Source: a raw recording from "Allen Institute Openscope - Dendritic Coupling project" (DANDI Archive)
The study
Awake, head-fixed mice, free to run on a wheel, are habituated to Gabor-patch sequences and natural movies whose patterns are violated in later sessions. The authors ask whether coupling between apical dendrites and cell bodies of pyramidal neurons depends on how well visual input matches predictions.

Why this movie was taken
It is one of many recordings in the collection, not chosen for what it shows. Male mouse 635489 (Cux2-CreERT2;Camk2a-tTA;Ai93, 162 days old), primary visual cortex; layer 2/3 pyramidal neurons express GCaMP6f (brighter when calcium rises). Two-photon planes recorded together: left, nominally 42 µm, aimed at apical dendrites (may include upper somata); right, 154 µm, aimed at cell bodies. A bright cell can ghost at the same spot in the other panel. 'Fixed' Gabor sequences run throughout: four 0.3 s images, then 0.3 s blank, every 1.5 s; pattern-violating sequences at 7.8-10.5 and 31.9-37.6 s. Recorded running speed is 0 cm/s throughout. The 50.18 s excerpt has 160 frames, each averaging 3 raw frames (9.5 Hz), about 0.32 s, so faster changes are blurred. Motion-corrected and denoised by the authors; fixed contrast set separately per panel, gamma 0.7; trimmed and shrunk. Scale not recorded; orientation may be rotated or mirrored.

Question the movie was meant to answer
Does activity in each plane, and its relation between planes, differ between regular and pattern-violating sequences?

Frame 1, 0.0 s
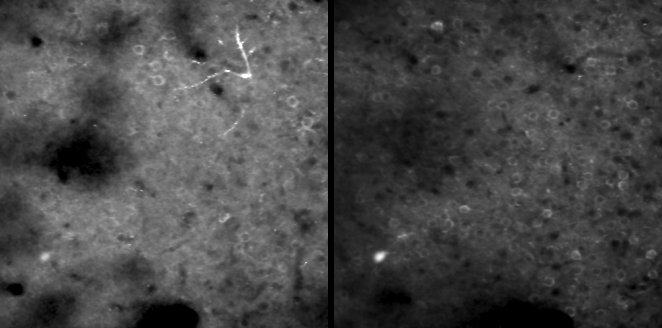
Layer 2/3 pyramidal neurons in this awake, stationary mouse are being sampled at two levels. In the deeper plane their cell bodies appear as many dim rings, because GCaMP6f fills the cytoplasm and is largely kept out of the nucleus. The shallower plane holds mostly fine, unresolved neuropil, with a few ring-like upper somata and one branching dendrite, bright from its forked junction along two arms and bearing short side projections that are probably spines. Blood vessels, which lack the indicator, leave dark gaps and shadows.

From other work, cell bodies and basal dendrites integrate much of the feedforward visual input, while apical tufts receive much of the feedback. Back-propagating spikes and local dendritic spikes can link the compartments by opening calcium channels. The experiment asks whether violating a learned Gabor sequence changes that link.

At this moment, during a regular sequence, activity looks sparse: most somata are faint. One deep soma is bright and filled in, suggesting high calcium or strong, possibly unhealthy, indicator expression; the matching spot in the shallow plane is probably its ghost. The bright dendrite could likewise be carrying a calcium event or simply express more indicator, and its parent soma cannot be identified here. Whether these signals decay will help separate the possibilities.

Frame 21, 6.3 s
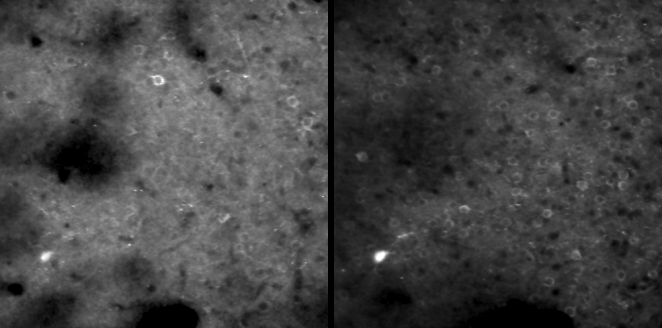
Individual layer 2/3 neurons are taking turns having brief calcium events while the regular sequences continue, before the first violation. Beneath them the fine neuropil in both planes brightens by a few percent about every 1.5 s (near 1.3, 2.8, 4.4 and 6.0 s), so many processes are probably weakly driven by each sequence. The bright dendrite answers the earlier question: both arms and a separate nearby segment dimmed together, mostly within a second, leaving a faint outline. It was therefore carrying a calcium event, and the shared decay suggests one cell. A back-propagating spike burst or a dendritic spike could explain it.

The very bright deep soma is active too, surging around 2.2 and 5.4 s as its thin deep dendrites lit up, then partly falling. Its shallow twin is probably a ghost, but a short shallow branch beyond that twin, without a deep counterpart, lights with both surges and could be its own apical branch. A stouter deep process nearby peaks slightly later, at 5.7 s.

An upper soma in the shallow plane fires at 1.6 s, together with a deep soma beside the vessel shadow, and again at 6.0 s; by 6.3 s it is already fading around its dark nucleus. Most neighbours remain quiet, so the same stimulus recruits few cells strongly.

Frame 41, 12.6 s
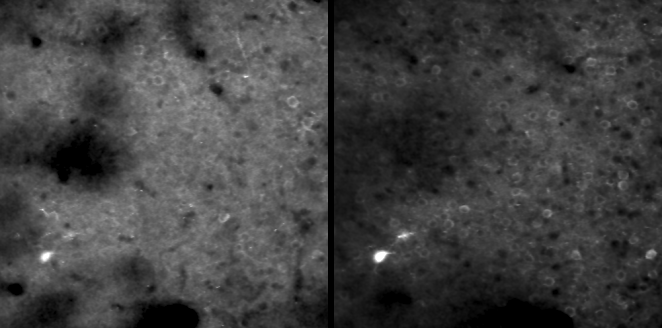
No population-wide surge accompanies the first violation (7.8-10.5 s), but its first sequence coincides with a widespread dendritic event. The upper soma active before it dims by 8.5 s, as GCaMP6f reports calcium being cleared. From 8.5 s several separated shallow segments light up, peak at 9.2 s and are gone by 9.8 s, together with short deep segments; no deep soma clearly matches them. Another upper soma flares at 9.2 s. In earlier work with this design the fourth image is replaced (PMC10860604), which would put the unexpected image at about 8.7-9.0 s. The segments begin around or before that, and the second violating sequence brings nothing comparable, so surprise is not established.

The stout deep process and a zigzag shallow branch also peak at 9.2 s. The persistently bright soma peaks later, at 9.8-10.1 s, with its own thin dendrites and the shallow branch beside its ghost. At 11.4 s the stout process flares again while that soma is dimming; both rise at 12.6 s. The process may therefore belong to a neighbouring cell rather than being this soma's main dendrite.

Two deep somata near the tissue edge flare together at 11.7 s, the brighter largely decayed by 12.6 s. Their shallow twins are probably ghosts; only a brief streak beside them lacks a deep counterpart.

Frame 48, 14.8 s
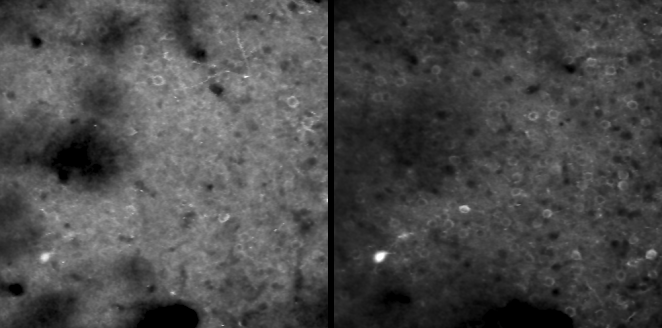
Activity moves from one small set of neurons to another while regular sequences continue. The persistently bright deep soma and the stout process near it are both recovering over about a second or more, and shallow signal near each fades too, as expected from calcium clearance and slow GCaMP6f decay. The soma itself stays bright, so high resting signal or strong expression remains likely.

From about 14.2 s, a long thin shallow dendrite becomes faintly visible, along with a separate process near its bright end, and by 14.8 s it can be traced over a long stretch. Near-synchronous brightening suggests a single cell. An upper soma near the dendrite's other end brightens only slightly and no connection is visible, so it is a weak candidate parent; back-propagation and a local dendritic spike both remain possible.

In the deep plane, one soma flares at 14.2 s and fades by 14.8 s, when two others brighten as the neuropil of both planes rises strongly. Such staggered recruitment during an unchanged pattern shows how much cells vary without any violation.

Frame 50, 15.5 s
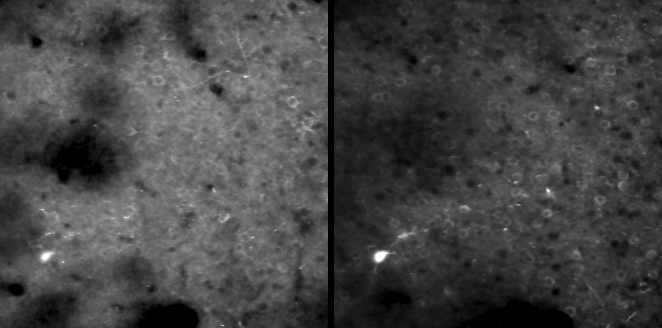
A stout deep process fires first and the persistently bright soma follows, during the regular sequence. The process peaks at 15.1 s, with a zigzag shallow branch brightening beside it, while the soma has barely begun to rise. By 15.5 s the process is already dimming as the soma, a stump on its opposite side and the shallow branch next to its ghost climb. As at 9.2-9.8 s, the two have different time courses. They may be neighbouring cells, each with its own shallow branches, or one cell whose dendrite leads its soma. The shallow branches have no deep twins at the same spots, so ghosting is an unlikely explanation for them.

The two deep somata active at 14.8 s subside, one within about 0.3 s and the other more slowly. Two thin deep dendrites far from the bright soma flare at 15.1 s and are already fading at 15.5 s, while compact spots brighten elsewhere, probably apical trunks of deeper neurons crossing the plane end-on.

The long shallow dendrite stays lit, suggesting prolonged or repeated calcium entry. Co-activity of a soma and shallow branches therefore occurs without a violation.

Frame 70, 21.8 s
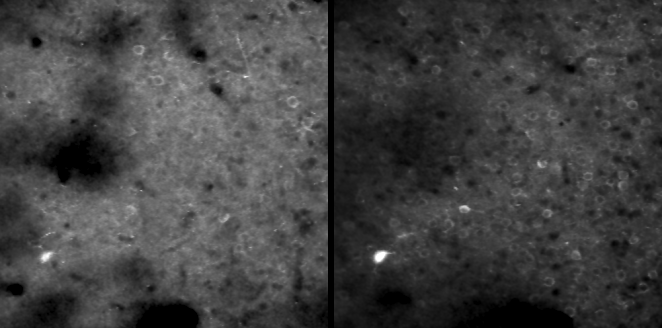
The forked shallow dendrite goes through two large, branch-wide calcium events about a second apart during regular sequences. By 17.4-17.7 s both arms, their spine-like projections and several detached nearby segments are bright together. They dip at 18.0 s, then brighten again to a second peak at 18.6 s, when the upright arm and junction exceed their first peak but the long arm stays weaker. By 20.8 s all are near their faint level. This shared time course supports one apical arbor dipping in and out of the plane; the weaker long arm suggests the second event invaded its branches unequally. Its bright junction is probably where the trunk arrives from below.

The long dendrite described at 14.8 s appears to be one arm of this fork. Its proposed parent upper soma now looks unlikely: that soma flares at 16.4 and 19.6 s, not with the fork's peaks. A deep soma at the tissue edge flares at 17.0-17.7 s but keeps fading through the 18.6 s peak, so it is a weak candidate too. A back-propagating burst and a dendritic spike both remain possible.

The persistently bright soma peaks near 16 s, declines, then surges again at 21.5 s. Other somata flare at different times, some together, including the upper soma and the deep one beside the vessel shadow at 16.4 s.

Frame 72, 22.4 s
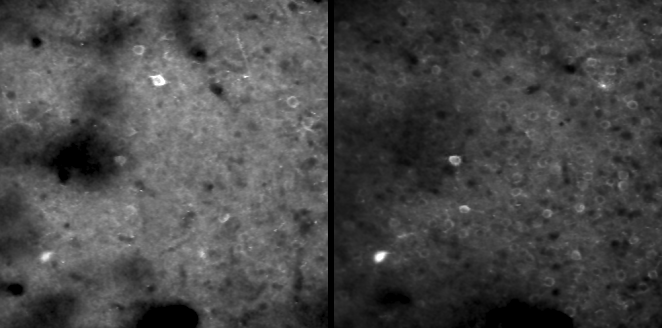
A handful of layer 2/3 neurons fire almost together, still during regular sequences. After little new activity at 22.1 s, an upper soma in the shallow plane jumps from a faint ring to one of the brightest cells there by 22.4 s, its cytoplasm and the stubs of its dendrites lit around a dimmer nucleus. A rise within one 0.3 s frame fits a spike burst opening voltage-gated calcium channels. No deep twin appears, so this signal belongs to the upper cell.

In the same frame a deep soma flares, with a weaker shallow copy beside the large vessel shadow that is probably its ghost. A second deep soma brightens modestly, and a compact deep spot with fine processes lights up, possibly a dendrite crossing the plane. Faint shallow processes also appear on the vessel's far side.

Meanwhile the persistently bright cell's nearby shallow segments fade by 22.1 s, and another deep soma subsides. The upper soma and the deep one beside the vessel shadow also rose together at 1.6 and 16.4 s, each time in a similar part of the sequence, so shared drive from a recurring image is more likely than chance.

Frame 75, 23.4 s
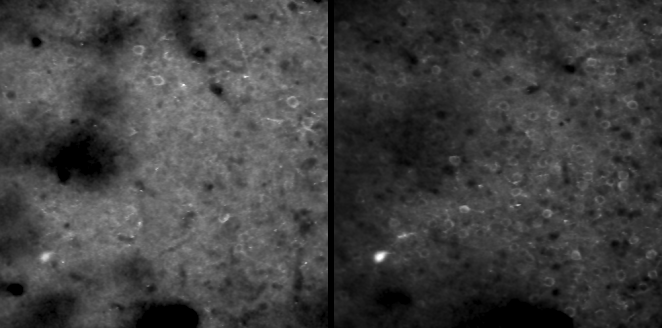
The cells that fired together are recovering while a different dendrite has its own brief calcium event, still during regular sequences. The upper soma stays bright at 22.7 s, then falls by 23.0 s and is almost back to a faint ring by 23.4 s, as expected when spiking stops, calcium is cleared and GCaMP6f unbinds it. The deep soma near the vessel shadow decays over the same period and its shallow copy disappears with it, which supports the ghost reading.

Near the forked arbor, a short shallow dendrite begins to light at 22.7 s, peaks at 23.0 s and is largely faded by 23.4 s, in step with a process at the field's edge. They may belong to one cell. The fork itself shows no matching surge, so they are probably not part of its arbor. No deep twin or co-active soma is evident, leaving a dendritic spike or back-propagation from an unseen soma possible.

By 23.4 s the stout process near the persistently bright soma brightens modestly while that soma keeps dimming. This again suggests that the process is not simply that soma's dendrite following its spikes.

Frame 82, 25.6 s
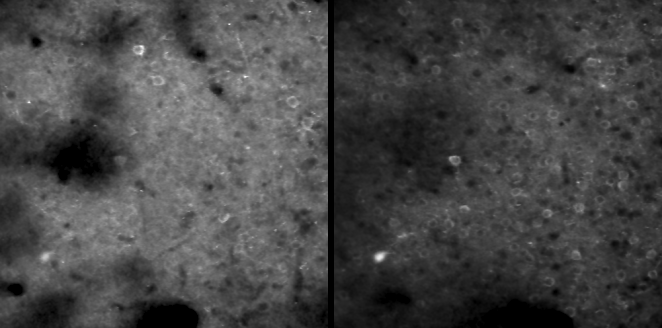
Part of the 22.4 s group fires again at 25.6 s, but with a different upper soma, again during regular sequences. A neighbour of the earlier upper soma jumps to a strong ring, as expected from a spike burst, while the earlier one stays a faint ring. The deep soma near the vessel shadow flares, its shallow ghost returns, and another deep soma brightens modestly. A compact deep spot with fine processes and faint shallow processes on the vessel's far side also light up. The roughly 3.2 s gap is close to two sequence cycles, so shared tuning to one image could explain the recurrence. The group did not fire at the cycle between, so responses are unreliable and membership changes from one cycle to the next.

Earlier, a compact process or cell edge near the fork peaks at 24.0 s and is gone by 24.6 s, without the fork joining. The stout process stays lit until about 24.0 s, then fades, while the persistently bright soma dims throughout. The neuropil of both planes falls to an unusually low level around 24.3-24.9 s without visible displacement, then recovers by 25.6 s, suggesting a brief lull in background activity.

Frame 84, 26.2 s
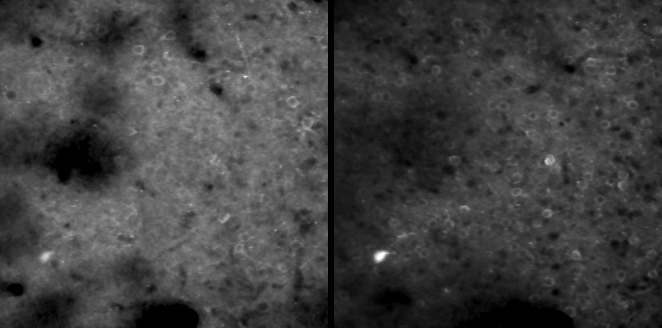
The group that fired at 25.6 s recovers quickly while a different neuron takes over, still during regular sequences. Its upper soma has lost most of its signal by 25.9 s and is again a faint ring by 26.2 s, as expected after a short burst leaving little calcium to clear. The deep soma near the vessel shadow dims alongside it, as do its shallow ghost, the compact deep spot and the faint processes beyond the vessel. The upper soma that led at 22.4 s remains quiet throughout, so the deep soma can fire without it.

By 25.9 s another deep soma has flared, and it stays bright at 26.2 s. A faint shallow copy at its matching spot is probably a ghost, so it gives no evidence of apical activation. At 26.2 s the persistently bright soma and the base of its thin dendrite brighten, while the stout process beyond changes little. A new burst may be starting near the soma, but one frame cannot establish spread.

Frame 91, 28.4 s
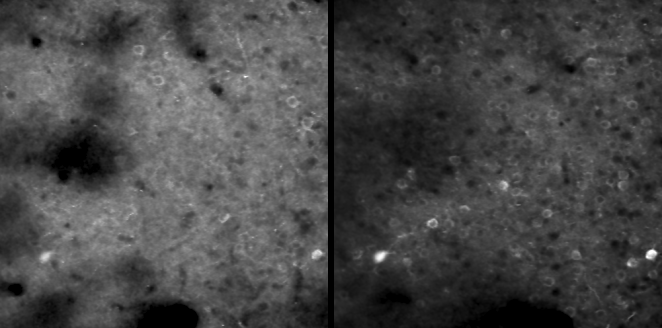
The upper soma and the deep soma near the vessel shadow that fired together at 22.4 s fire again, then a different set of deep neurons is recruited, still during regular sequences. Both rise by 26.8 s, along with a compact deep spot, and peak at 27.1 s; both have mostly decayed by 27.8 s as calcium is cleared. For the deep soma this comes one sequence cycle after its 25.6 s event, while the upper soma skipped that cycle. The timing strengthens the case for shared tuning to one phase of the sequence. Neither has fired again by 28.4 s, however, so their responses remain unreliable.

From 28.1 s several scattered deep somata brighten, strongest at one edge, and at 28.4 s a thin deep process joins them. The edge soma and its deep neighbour also fired together at 11.7 s, so common input is plausible, and they rise earlier in the sequence than the first group. The edge soma's shallow twin is probably a ghost, so it does not show apical activation. The persistently bright cell's suspected burst did not develop.

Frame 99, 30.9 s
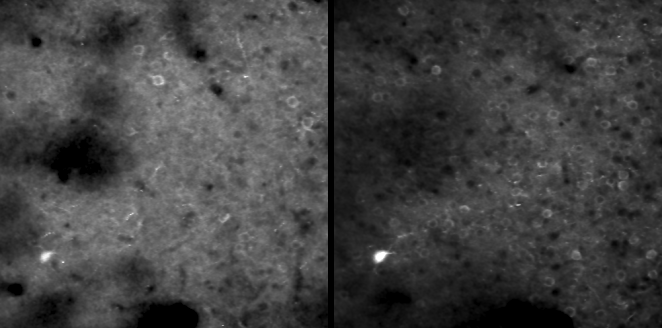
The recurring upper soma fires strongly during regular sequences, just before the second violation, but with a new deep partner. It begins to brighten at 29.7 s, peaks with its dendrite stubs at 30.0-30.3 s, and is nearly back to a ring by 30.9 s. Such a large rise suggests a longer or denser spike burst; display saturation probably hides its nucleus. The deep soma beside the large vessel shadow stays quiet. Instead another deep soma flares at 30.0-30.3 s with its own shallow ghost. The upper cell's roughly 3 s gap is again about two sequence cycles, favouring unreliable responses locked to one phase of the sequence, while its partners change.

Before that, the cluster of separated shallow segments last seen together at 9.2 s lights up again at 29.4-29.7 s and largely fades by 30.0 s, as short deep segments light with it. This recurrence during a regular sequence weakens a surprise explanation for its first event. The fork and upper soma are not in step with it, so its parent remains unknown.

The persistently bright soma brightens at 28.7-29.0 s with the shallow branch beside its ghost, while the stout process stays dim; the soma and branch rise again at 30.6-30.9 s. This supports the branch, not the stout process, as part of this cell.

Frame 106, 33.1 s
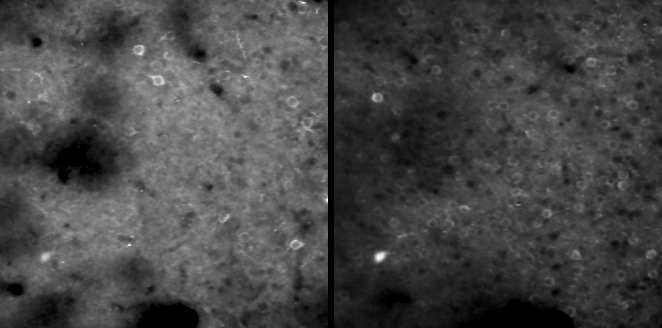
As the second violation begins (31.9 s), one set of cells is recovering and another is recruited. The persistently bright soma declines and its nearby shallow branch fades, so its suspected burst does not build. A short shallow dendrite near it lights at 31.2 s and fades, while an upper soma peaks at 31.6 s and is largely a ring again by 32.2 s. Both events start before the violation, so it cannot have caused them.

From 32.8 s a deep soma brightens, clearer at 33.1 s. The faint shallow signal directly over it is weak enough to be a ghost. Fine shallow processes around it, one branching and one a short streak, have no deep twins and are real, but the branching one also lit at 22.4-22.7 s when this soma was quiet, so they are poor evidence for its apical branches. A separate upper soma flares at 33.1 s without a clear deep twin, and two others re-brighten.

In earlier work with this design the surprise replaces the fourth image (PMC10860604), which would fall just before this recruitment. It could reflect that image, but it also falls about two cycles after the 30.0 s peak, so regular sequence-locked firing or chance remains possible.

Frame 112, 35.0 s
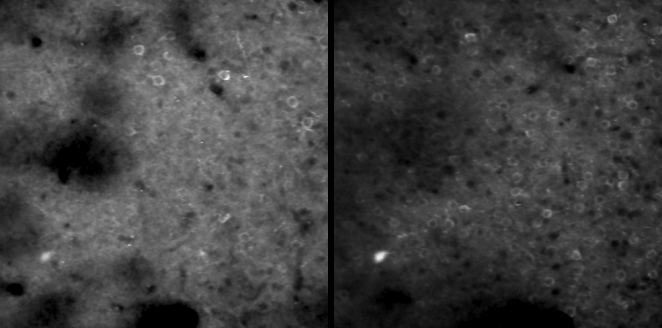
Individual layer 2/3 cells keep trading brief bursts through the second violation, with no population-wide surge. The deep soma active at 33.1 s and the shallow signal around its matching spot recover together, both down to about a quarter to a third by 33.5 s with a small remainder afterward. Since a ghost would follow the soma in the same way, and the branching process beside it has been active without this soma before, the shared decay does not show that body and apical branches were active together.

Two neighbouring upper somata dim by 33.8 s, then brighten together at 34.4 s and are declining by 35.0 s. Their return about 1.3 s after the previous bright frame is close to one sequence cycle at this sampling. Shared drive from a recurring image is therefore as plausible as a surprise response. Several deep somata flare briefly with them at 34.4 s, including the one near the large vessel shadow.

At 35.0 s the active set has changed again: another upper soma near a vessel and two separate deep somata brighten. None has an obvious partner in the other plane, so these events do not show somatic-apical coupling.

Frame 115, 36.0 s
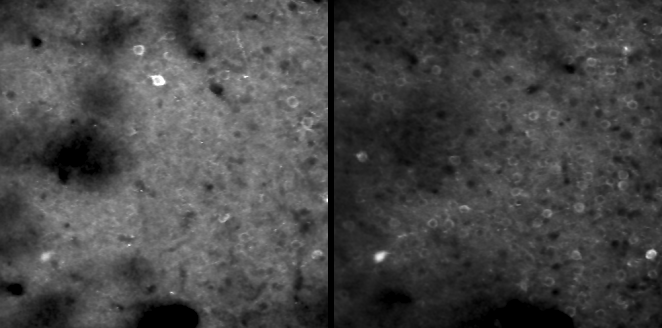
The recurring upper soma fires at 36.0 s, now inside the second violation. Only a modest ring at 35.7 s, it becomes intensely bright with a dendrite stub within one frame, as expected from a strong spike burst. No deep twin appears, so the signal is its own. A neighbouring upper soma brightens with it. The deep soma that usually joins, beside the vessel shadow, stays nearly quiet; instead one on the shadow's opposite side lights up, a cell that also fired with this upper soma at 6.0 and 7.6 s. The compact deep spot now lit is also a different one. This event falls about four sequence cycles after the 30.0 s peak, near the same phase. That favours unreliable, sequence-locked responses with changing partners over a response created by surprise, although a violation could still change their strength.

Before this, the upper soma and two deep somata active at 35.0 s have largely faded by 35.3 s, suggesting short bursts. By 35.7 s a deep soma at the tissue edge flares and stays bright; its fainter shallow twin is probably a ghost, so apical activation is not shown. Another deep soma brightens at 35.7 s, then declines.

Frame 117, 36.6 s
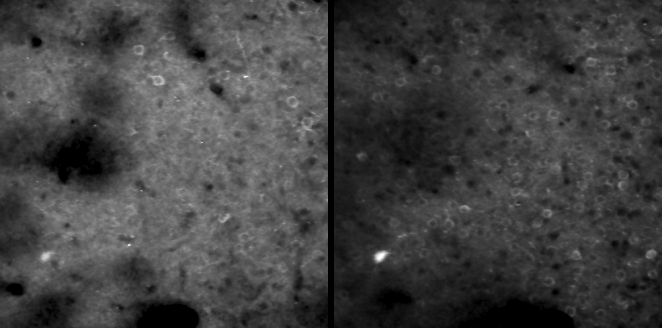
The cells that fired at 36.0 s are recovering, and no comparable new group replaces them although the violation continues. The upper soma has lost much of its signal by 36.3 s and is a modest ring around its dark nucleus by 36.6 s, as expected if spiking stopped and calcium was being cleared. A neighbouring upper soma dims with it.

The compact deep spot is already nearly gone at 36.3 s, while the deep soma on the far side of the vessel shadow stays raised and has halved by 36.6 s. If the spot is a dendrite crossing the plane, its small volume would let calcium clear faster, though a smaller or earlier event would look the same. The deep edge soma, which peaked at 35.7 s, is already well down at 36.3 s and keeps dimming together with its shallow twin, supporting the ghost reading.

The persistently bright soma brightens slightly at 36.3-36.6 s, but the stout process does not follow. The unexpected images are therefore not sustaining activity in these cells.

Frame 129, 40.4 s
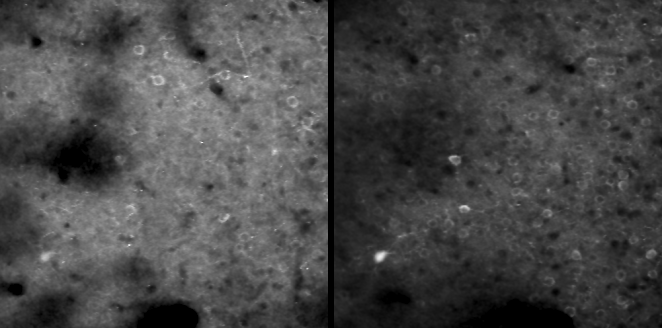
The recurring upper soma fires twice more as the violation ends and regular sequences resume at 37.6 s. At 37.6 s it and a neighbouring upper soma brighten together with a deep soma, one cycle after 36.0 s. From 38.8 s it jumps again, from a ring at 38.5 s to a display-saturated cell at 39.1 s, then is nearly a ring by 39.8 s. This time the deep soma near the vessel shadow and the usual compact deep spot join it. So strong a burst needs no concurrent violation and again favours unreliable, sequence-locked firing.

Another deep soma flares with them and fades more slowly, a thin process beside it staying visible. Its shallow twin is probably a ghost. The soma near the vessel shadow dims by 39.8 s, then re-brightens at 40.4 s without the upper soma, so the group's members are not tightly tied.

Before this, scattered deep processes light briefly at 38.5 s. From 39.8 s, the fork's long arm brightens, and by 40.4 s an upper soma touching its path does too, while the other arm does not. This reopens the question of a parent there, though the arm may simply pass over it.

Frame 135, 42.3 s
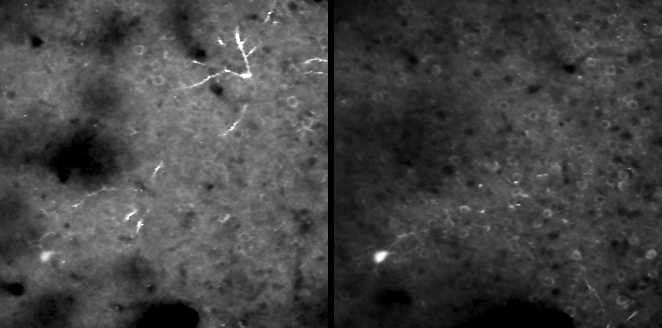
A widespread dendritic calcium event erupts during regular sequences, more than 4 s after the last violation. From 42.0 s both fork arms, their spine-like projections and detached neighbouring segments begin to brighten, and by 42.3 s they are intense. Nearby somatic rings stay steady, so a focus shift is unlikely. The separate shallow cluster toward the persistently bright cell starts with them, and short deep segments light up at 42.3 s. That cluster was active at 9.2 and 29.4 s, with similar deep segments but without the fork, so it more likely belongs to a second neuron that is coactive here. A faint deep spot directly under the fork's junction rises with it, either a ghost or its trunk, but no deep soma jumps with the fork, so back-propagation and a dendritic spike remain indistinguishable.

The upper soma on the long arm's path fades by 41.0 s and stays dim at 42.3 s, which weakens the parent reading revived at 40.4 s.

Earlier, the persistently bright soma and the shallow branch beside its ghost brighten around 41.3-41.7 s, then decline, while the stout process stays dim. Two deep somata flare at 41.7 s and fade; thin processes near them light as they do so, without a proven connection.

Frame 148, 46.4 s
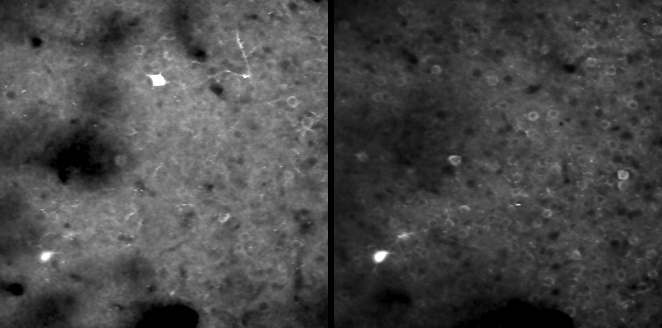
Three dendritic systems take turns during regular sequences. The fork event largely fades by 42.9-43.9 s. It rebuilds from 45.1 s, peaks at 45.5 s and is fading by 46.4 s. The nearby detached segments return with it, but the distant shallow cluster does not match that surge, which further separates the two.

Between the fork's events, the persistently bright soma surges from 42.9 s, with the shallow branch beside its ghost. About a second later, at 43.9-44.2 s, the stout process erupts: fine deep processes radiate from it and the zigzag shallow branch above lights intensely. The fine processes fade by 45.1 s, when the stout process and zigzag peak again, consistent with faster clearance in small volumes. The zigzag has repeatedly followed the stout process and not the soma. It is therefore better explained as a shallow branch of a second cell beside the bright soma than as that soma's own tuft, although one cell with independent branches is not excluded.

At 46.4 s the recurring upper soma saturates, joined by the deep soma near the vessel shadow and, more weakly, by the one across that shadow. The upper ring had brightened modestly at 45.1 s, about one cycle earlier, so some apparent misses may be weak sequence-locked responses.

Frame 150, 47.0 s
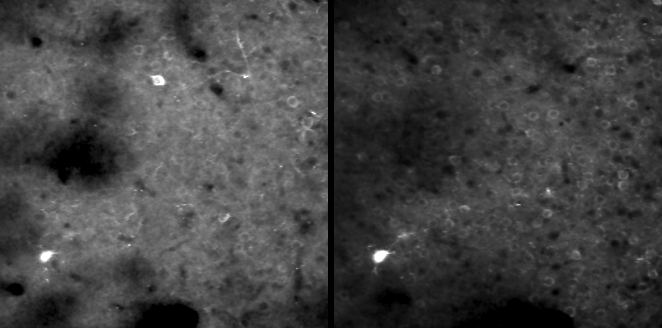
The recurring group is now recovering, but its members let go at different rates. The upper soma stays display-saturated through 46.7 s and only by 47.0 s shows a dimmer nucleus, still very bright. The deep soma near the vessel shadow has already lost most of its signal by 46.7 s, and its shallow ghost goes with it, while the deep soma across the shadow peaks at 46.7 s. The upper cell therefore probably fired a longer or denser burst, leaving more calcium to clear, although saturation hides its true peak.

The fork's arms keep fading while this soma is at its brightest. Although the long arm runs toward it, this argues against the soma driving the arbor's calcium events.

The persistently bright soma surges again at 46.7-47.0 s, reaching one of its highest levels, and a short process opposite the stout one becomes clearer with it. The stout process keeps fading meanwhile, so it does not report this soma's activity. At 47.0 s a short shallow process near the tissue edge and a compact deep spot with fine processes light up. Neither has a clear partner in the other plane, so they show no soma-dendrite coupling.

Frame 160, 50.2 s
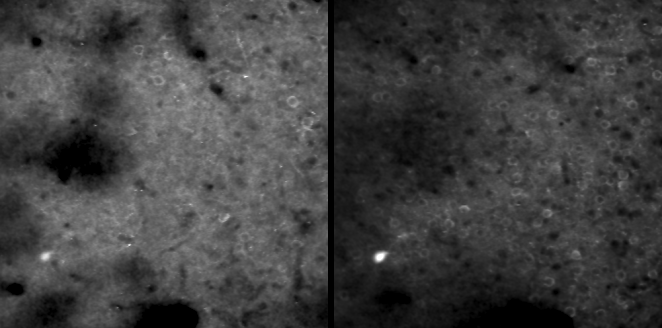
The recorded layer 2/3 cells settle toward low activity after one more brief round of events during regular sequences. By 47.7 s the recurring upper soma is only a moderately bright ring, while shallow segments light up near one tissue edge and in a distant cluster toward the persistently bright cell. Most fade by 48.0 s. They have no clear deep-soma partner and the fork does not join. The distant cluster was active at 9.2, 29.4 and 42.3 s, with the fork only at 42.3 s, so it probably belongs to another neuron.

A neighbouring upper soma flares at 48.0 s, about one cycle after the 46.4 s burst, then fades by 48.6 s; the recurring soma shows no comparable return. A single deep soma brightens modestly around 49.3-49.6 s.

The persistently bright soma and its shallow twin dim together, supporting ghosting. Neither became a ring, even where the ghost was not saturated, so strong, nucleus-filling expression probably adds to its bursts. Across this excerpt, strong events occur with and without violations, so two violations cannot establish a change in somatic-apical coupling.

